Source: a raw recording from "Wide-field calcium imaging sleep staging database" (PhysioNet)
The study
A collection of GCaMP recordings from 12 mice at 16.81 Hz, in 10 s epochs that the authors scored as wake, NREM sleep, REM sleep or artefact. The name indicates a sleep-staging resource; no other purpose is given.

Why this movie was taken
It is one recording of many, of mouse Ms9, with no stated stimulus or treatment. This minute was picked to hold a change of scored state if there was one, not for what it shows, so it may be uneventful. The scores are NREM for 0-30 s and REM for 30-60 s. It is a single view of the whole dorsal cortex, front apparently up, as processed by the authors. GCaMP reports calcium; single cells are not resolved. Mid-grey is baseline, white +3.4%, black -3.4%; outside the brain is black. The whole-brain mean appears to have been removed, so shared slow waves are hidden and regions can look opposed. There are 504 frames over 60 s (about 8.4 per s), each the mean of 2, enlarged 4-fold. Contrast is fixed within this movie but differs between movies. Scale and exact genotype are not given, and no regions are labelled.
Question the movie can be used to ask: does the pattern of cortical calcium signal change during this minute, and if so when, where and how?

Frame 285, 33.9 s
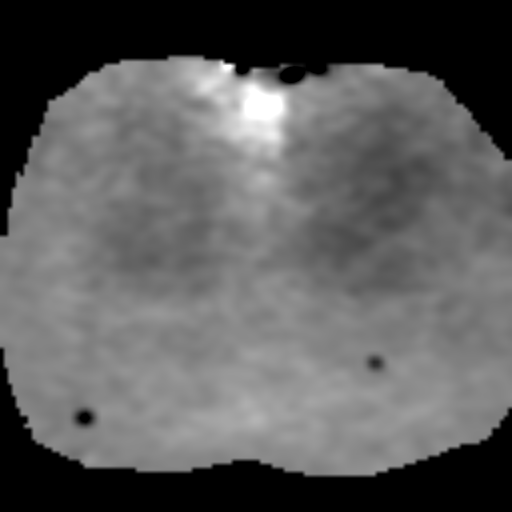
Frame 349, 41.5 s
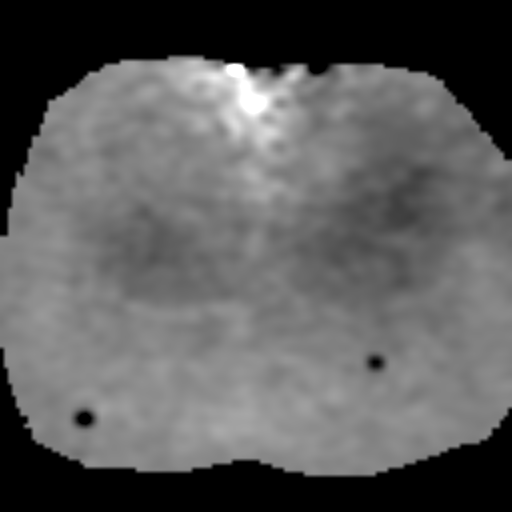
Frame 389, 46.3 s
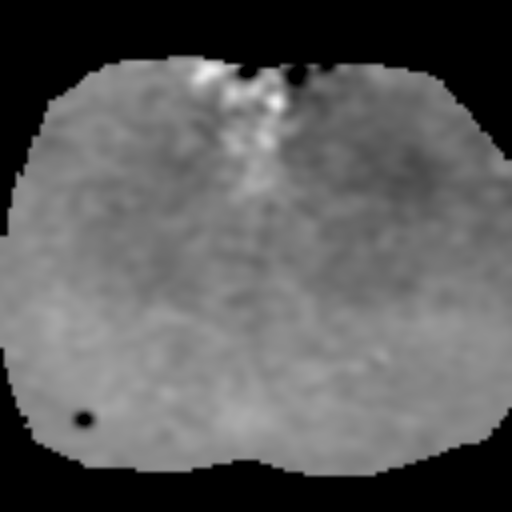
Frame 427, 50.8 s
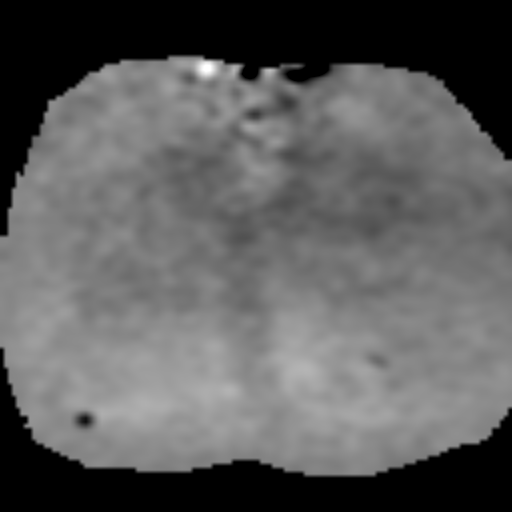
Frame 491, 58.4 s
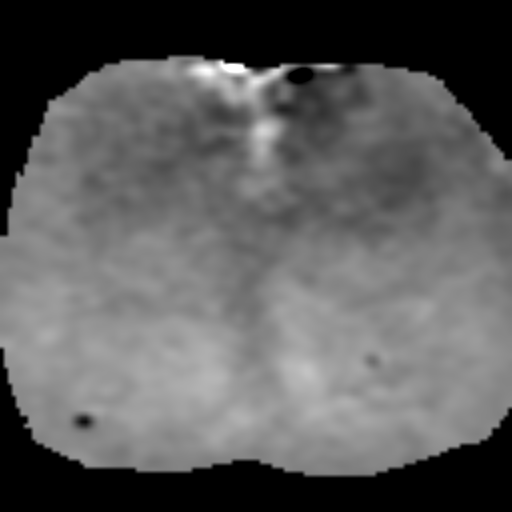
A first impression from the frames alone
Early REM seems to contain a limited central-deficit phase that ends while REM is still scored. Seen: the paired central low recovers between about 42 and 44.5 s, while frontal calcium falls on both sides. From earlier comparison: another REM entry of this mouse also loses its central deficit about 10 s after scored REM begins. Inference: REM entry may have an early sensorimotor-low phase followed by a different, posterior-dominant regime, as an ordered sequence rather than one REM map. Two entries in one mouse are weak evidence.

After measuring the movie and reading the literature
REM-entry central dip: no shared order shown
In this sleeping mouse a paired low signal in the middle of the cortex does fade about 12 s after scored REM sleep begins, but it had started about 19 s before REM and the proposed order, a low that ends and gives way to a lasting rise at the back, was seen in this one REM entry out of four.

The test that would decide this, REM maps against EEG-timed onset with shuffled order, cannot be run: there are four REM entries from three mice, scored in 10 s steps. The whole proposed order appears in 1 of 4.

In the main movie the paired central low eases from about -0.9 to -0.33% between 40-42 and 44-46 s. Medial frontal signal falls on both sides slightly later; right lateral frontal was already low. Posterior signal then rises to about 0.9%, and the map does change, from an own-template similarity of 0.94 to 0.45 by the end. With the frontal midline left out, early and late maps remain alike, 0.78.

The low is not confined to early REM. It starts near 11 s, about 19 s before scored REM, and recovers by as much at 16.5 s in NREM. In Ms9_fc8 it ends at 39.5 s, but the posterior high then collapses, which resembles arousal (inference, no EMG). In Ms2_fc7 it eases at 36-40 s, then deepens to -0.93% just as posterior peaks. Ms1_fc7 has no paired central low in REM.

Some results go against my reading. Central easing falls within about 13 s of scored REM in all three entries that have the low, and posterior strengthening comes late in 3 of 4. Buildup before REM is seen in 3 of 4 entries, not in Ms1_fc7. These leave room for some timing within REM, but not for the order proposed.

The signal is also not cleanly neural. Vessel-like texture tracks the central trace at 0.88, beyond displaced templates (0.4% of 500 as high) and time shifts (none). But it follows central size at most times (r = 0.81), so signal weakened over vessels, blood volume or displacement could each produce it. Mean removal, the authors' unknown correction and frame averaging shape what is seen: removal can set the sign of a region, though not the differences between regions. A one-minute excerpt cannot show later REM.

The nearest paper opened, PMC9653484, reports the posterior-high, sensorimotor-low REM map, its increase before REM and its variation within REM. Published blood-volume waves and waking constriction are vascular alternatives. The most likely account is that known map fluctuating, with an unresolved vascular share. Separable central and posterior timing remains possible and weakly supported. EEG-timed bouts, face or eye video and hemoglobin channels are needed.

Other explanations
Probabilities overlap. 
1. Ordered central-low then posterior-dominant REM phases as a general rule: about 10%. For: the main movie (posterior 0.45 to 0.9% at 44-52 s as central stays raised); late posterior rise in 3 of 4 entries; central easing in 3 of 4. Against: whole order in 1 of 4; Ms2_fc7 has its deepest central low (-0.93%) with its highest posterior (0.91%) at 52-56 s; Ms9_fc8 posterior falls to -0.38%; Ms1_fc7 central is about 0 in REM; central low starts before REM in the main movie.
2. Brief arousal or twitch: about 25% for main, 60% for Ms9_fc8. For: Ms9_fc8 loses the REM-like map and gains frontal high; fine texture changes near 44.5 s in main and 39 s in Ms9_fc8 (spots not excluded). Against: no frame-difference jump; main keeps posterior high; the NREM-to-wake control gives mixed texture signs, -0.39 and +0.43; no EMG.
3. Mainly hemodynamic residue: about 25%. For: texture coupling; central versus frontal midline vessel region -0.89 and -0.95; published REM blood-volume changes. Against: broad bilateral central map; passive vessel outlines explain texture too; the correction is unknown.
4. Mean removal alone: about 10%. It sets sign and zero level; re-referencing without the frontal region shifts values by about 0.1% and the step remains. Differences between regions survive it.
5. Tonic/phasic REM alternation: about 25%, untestable here.

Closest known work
PMC9653484 (nearest; opened, passages). Same: cortex-wide calcium in head-fixed mice with global signal removed; occipital/retrosplenial high and sensorimotor low in REM; REM-like states increase over the 20 s before REM; pattern fluctuates and differs between phasic and tonic REM. Differs: no fixed central-low-then-posterior order in the passages read. Captions to Figs 4b-c and 6a suggest these show within-REM fluctuation and pre-REM buildup. Left as new: only the possible late posterior strengthening (3 of 4 entries) and separable central timing, both weak.
PMC13408869 (opened, passages): slow posterior-to-anterior wave, about 15 s, in blood volume, beginning about 50 s before REM; not calcium.
PMC7758068 (opened, passages): large REM blood-volume rise; arterioles constrict within seconds of waking; not a cortex-wide calcium sequence.
PMC9705305 (opened, passages): phasic cortical blood-volume bouts in rat REM by ultrasound.
PMC8143210 (not opened; search text only): two-photon calcium over sleep episodes, no cortex-wide map.

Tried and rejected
Corrected from my first version: (a) that Ms2_fc7 has a simply persistent central low: it eases at 36-40 s and returns; (b) that the 16.5 s recovery shows little vessel texture: with matched windows it shows some, and texture scales with central size generally; (c) pre-REM buildup as universal: absent in Ms1_fc7. 
Band power and frame difference gave no clear event at 42-45 s in main or 39.5 s in Ms9_fc8; band power rises near scored waking in Ms3_fc11 and Ms9_fc1, so it detects some arousals. Fine-texture step size without spots was nearly flat in main but peaked at 40 s in Ms9_fc8. K-means, fitted separately per movie, changes at about 46 s in main and gives no testable common order. ROIs in Ms2 and Ms1 were placed by eye on unaligned views. No cross-mouse template test was run. Ms3_fc11's REM onset is outside its movie.

